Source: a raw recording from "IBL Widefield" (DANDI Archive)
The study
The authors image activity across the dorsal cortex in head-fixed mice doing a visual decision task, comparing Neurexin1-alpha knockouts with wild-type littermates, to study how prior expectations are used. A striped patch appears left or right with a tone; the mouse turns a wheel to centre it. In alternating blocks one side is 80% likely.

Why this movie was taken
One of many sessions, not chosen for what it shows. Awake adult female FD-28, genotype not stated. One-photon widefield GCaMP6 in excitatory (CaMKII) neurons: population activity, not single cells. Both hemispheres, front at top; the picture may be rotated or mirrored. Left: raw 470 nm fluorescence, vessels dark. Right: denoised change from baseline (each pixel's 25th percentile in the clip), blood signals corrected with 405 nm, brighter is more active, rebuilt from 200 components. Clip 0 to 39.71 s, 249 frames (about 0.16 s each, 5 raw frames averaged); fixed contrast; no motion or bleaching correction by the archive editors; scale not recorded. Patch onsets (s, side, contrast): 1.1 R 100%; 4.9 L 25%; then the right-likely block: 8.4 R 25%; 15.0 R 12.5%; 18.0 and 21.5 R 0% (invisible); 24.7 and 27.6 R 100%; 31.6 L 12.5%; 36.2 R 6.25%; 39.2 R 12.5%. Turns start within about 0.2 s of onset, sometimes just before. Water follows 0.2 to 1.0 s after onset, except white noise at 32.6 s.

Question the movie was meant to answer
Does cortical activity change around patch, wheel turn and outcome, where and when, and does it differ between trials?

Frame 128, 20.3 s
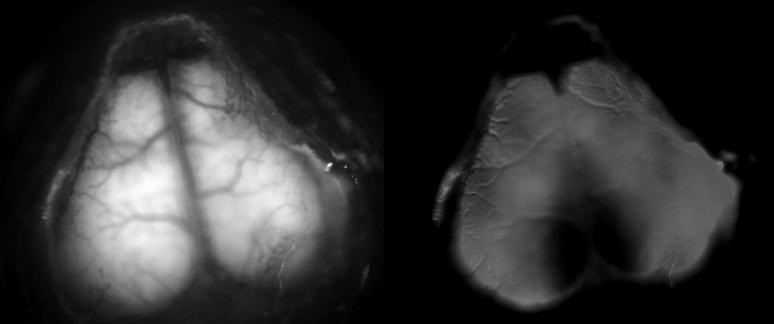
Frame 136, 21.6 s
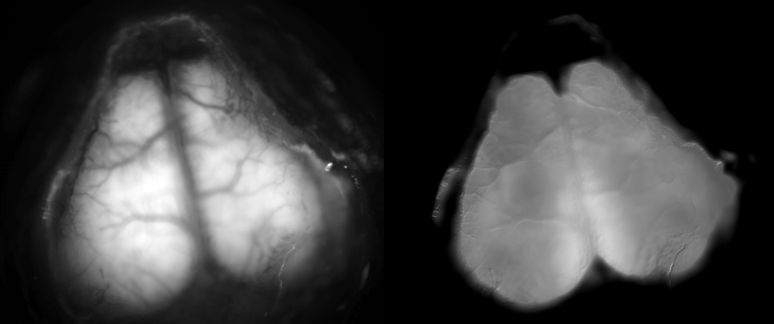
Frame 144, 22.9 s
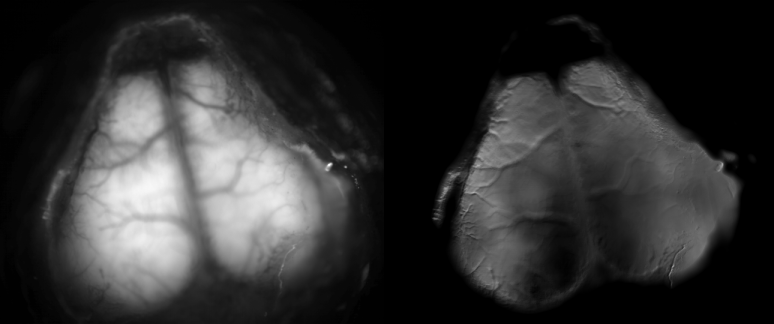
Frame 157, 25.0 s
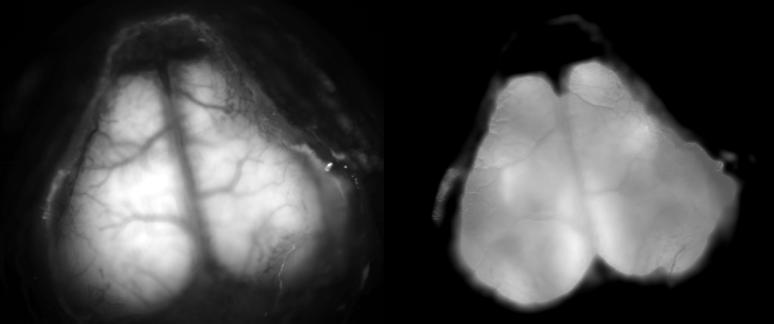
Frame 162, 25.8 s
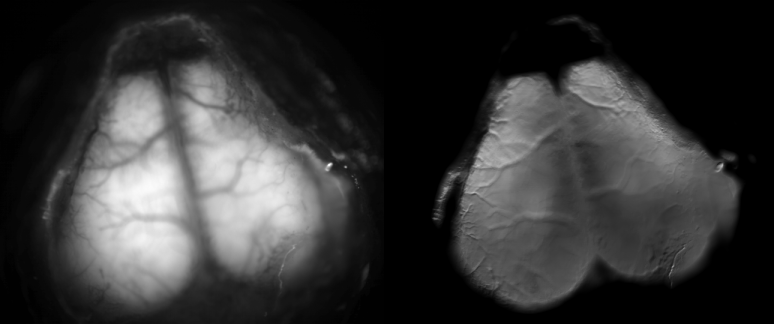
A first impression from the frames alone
Retrosplenial cortex dips on alternate frames after a trial, at the sampling limit, so a faster rhythm may be hidden. Seen: retrosplenial excitatory activity dips at 22.3, 22.6 and 22.9 s on both sides, with partial refilling between. These are alternate frames, about 0.32 s apart, which is the fastest rhythm this frame rate can show. Slower swings of the same area occur at 19.1 to 20.3, 28.0 to 28.8 and 38.1 to 38.4 s. Inference: the retrosplenial network may enter a rhythmic state of about 3 Hz, or a faster rhythm (cortical, licking or breathing-linked) may be aliased into these dips. The pattern is less regular elsewhere, which would fit brief oscillatory bouts rather than a constant pulse artefact.

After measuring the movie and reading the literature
Flickering midline cortex is real, rhythm is unproven
Activity near the midline at the back of one mouse's cortex dipped on every second picture for under a second after 2 of 10 trials, but this area fluctuates quickly all the time, and one short clip cannot show whether these dips are a rhythm.

Not testable here: full-rate spectrum, 405 nm control, licking, breathing, pulse and a second movie. The cause and true frequency therefore remain open.

The first reader saw posterior midline cortex, taken to be retrosplenial, dip on alternate frames after the 21.5 s trial. The dips are real. The trace falls to -1.7, -1.8 and -3.6% at frames 140, 142 and 144 and refills to about -0.1 and 0.6% between. They cover both hemispheres along the midline and spread into medial visual cortex; lateral visual, somatosensory and motor regions alternate by 0.4% or less. The raw 470 nm image shows the same size and map, so the correction did not create them. Flicker, clipping and image motion do not explain them. The embossed relief in the processed panel does follow this activity, but the raw picture does not move with it; I infer component mixing.

A similar run follows the next trial, with nearly the same map. That makes 2 runs, after 2 of 10 trials.

Is it a rhythm? The evidence is mixed and mostly unfavourable. This area fluctuates fast throughout, with power at 1.5-2.5 Hz over four times that of medial visual cortex and over ten times that of the other regions. There is no peak near 3 Hz. Random traces with the same spectrum match the strongest alternation in 23-24% of cases, and in 71% once the average trial response is removed. The test detects an added alternation of 2%. Against my reading, run counts exceed chance at some thresholds (P=0.017 for runs following trials with steps above 1%; P=0.004-0.005 for small steps after removing the trial average) but not at others (P up to 1.0). These are uncorrected and were chosen after the event was seen.

Averaging and 6.27 Hz sampling shape the alternate-frame look. Five hertz would fold to about 1.3 Hz, not to alternate frames; 9.4 Hz would, but strongly weakened. A sinus or pulse contribution is unlikely but not excluded: the signal is as strong over the sagittal sinus as beside it.

Bilateral ongoing activity strongest near the midline is known (PMC6510533). Five-hertz retrosplenial bouts (PMC12894671) and a ketamine-induced 1-3 Hz rhythm (described in PMC8686110) are the nearest rhythmic precedents. The dataset's preprint could not be reached.

My reading: ordinary broadband retrosplenial fluctuation that briefly alternated at the frame limit (about 65%), in one mouse of unknown genotype.

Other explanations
1. Brief true RSC bouts near 3 Hz after some trials (about 12%). For: 2 runs with the same map after 2 consecutive trials, and the nominally significant run counts above. Against: no spectral peak; amplitude within surrogates; 8 of 10 trials lack a run in the unadjusted trace.
2. Faster neural rhythm aliased by 6.27 Hz sampling (about 12%). For: 5-frame averaging does not abolish all faster signal; 4.7-5 Hz would fold to about 1.3-1.6 Hz (arithmetic), where RSC has a weak hump; 5 Hz RSC bouts are published. Against: hump within AR noise (P 0.33-0.83); 5 Hz does not fold to alternate frames, which needs about 3.1 or 9.4 Hz, the latter cut to about 0.2; licking at 6-7 Hz would be nearly nulled. Not testable further with this file.
3. Pulse, breathing or sinus-related optical signal (about 8%). For: centred on the midline and as strong over the sagittal sinus (2.4-2.5%) as on its flanks; no 405 nm trace. Against: broad, extending into medial visual cortex; lateral vein only 0.6-0.7%; a large change for haemodynamics in 0.16 s (inference).
4. Motion, LED or frame-parity flicker, clipping or correction artefact (about 3%). Tested, not supported; the motion estimator recovers only about 0.4 of an injected shift.

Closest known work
Nearest: PMC6510533 (opened, passages): widefield voltage and calcium imaging, including Camk2a-tTA;tetO-GCaMP6s mice; ongoing activity is bilateral, most so near the midline, at all measured frequencies (2-7 Hz tested for voltage). Same: fast, bilateral, midline-weighted fluctuation. What is left as new: only the alternate-frame pattern after 2 of 10 trials, which is not established as a rhythm.
PMC12894671 (opened, passages): voltage imaging in awake mice, spontaneous and visually evoked 5 Hz bouts of about 0.5-0.7 s in V1 with co-occurring RSC bouts, enhanced by 5-HT2A agonists. Same: area, brief bouts. Differs: voltage, 5 Hz, with V1; here lateral visual ROIs alternate by less than 0.2%.
PMC7758730 (opened, passages): 3-6 Hz widefield power falls globally in Choice compared with Miss trials, more in somatosensory than retrosplenial cortex. Differs: global.
PMC8686110 (opened, passages): commentary describing Vesuna et al., ketamine 1-3 Hz retrosplenial rhythm in mice, 3 Hz posteromedial rhythm in a patient. Differs: drug or epilepsy. Original not opened.
PMC11116703 (opened, passages): retrosplenial components dominate in anaesthesia and decline toward waking.
PMC12408363 (opened, passages): IBL widefield on priors; passages read do not treat rhythm.

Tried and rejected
Frame-parity flicker: absent. Clipping: not at these frames. Image motion: an apparent link in right-panel vessel relief persisted with a mask outside RSC but was absent in the raw panel, where an injected 0.03 px shift was detectable though under-recovered. Regressing RSC on that relief removes 77% of its fast variance; not used as a correction because I infer the relief carries RSC activity. Spectral hump at 1.4-1.6 Hz: within AR noise. Trial locking: nominal P values of 0.01-0.05 in some windows or thresholds, not in others; not claimed. Aliasing: could not be broken.
Effect of processing: averaging 5 raw frames and sampling at 6.27 Hz sets the alternate-frame look and could turn broadband or faster activity into it. The excerpt was not chosen for this event, but the event was picked afterwards as the most striking. SVD reconstruction did not create it, since the raw panel shows it.

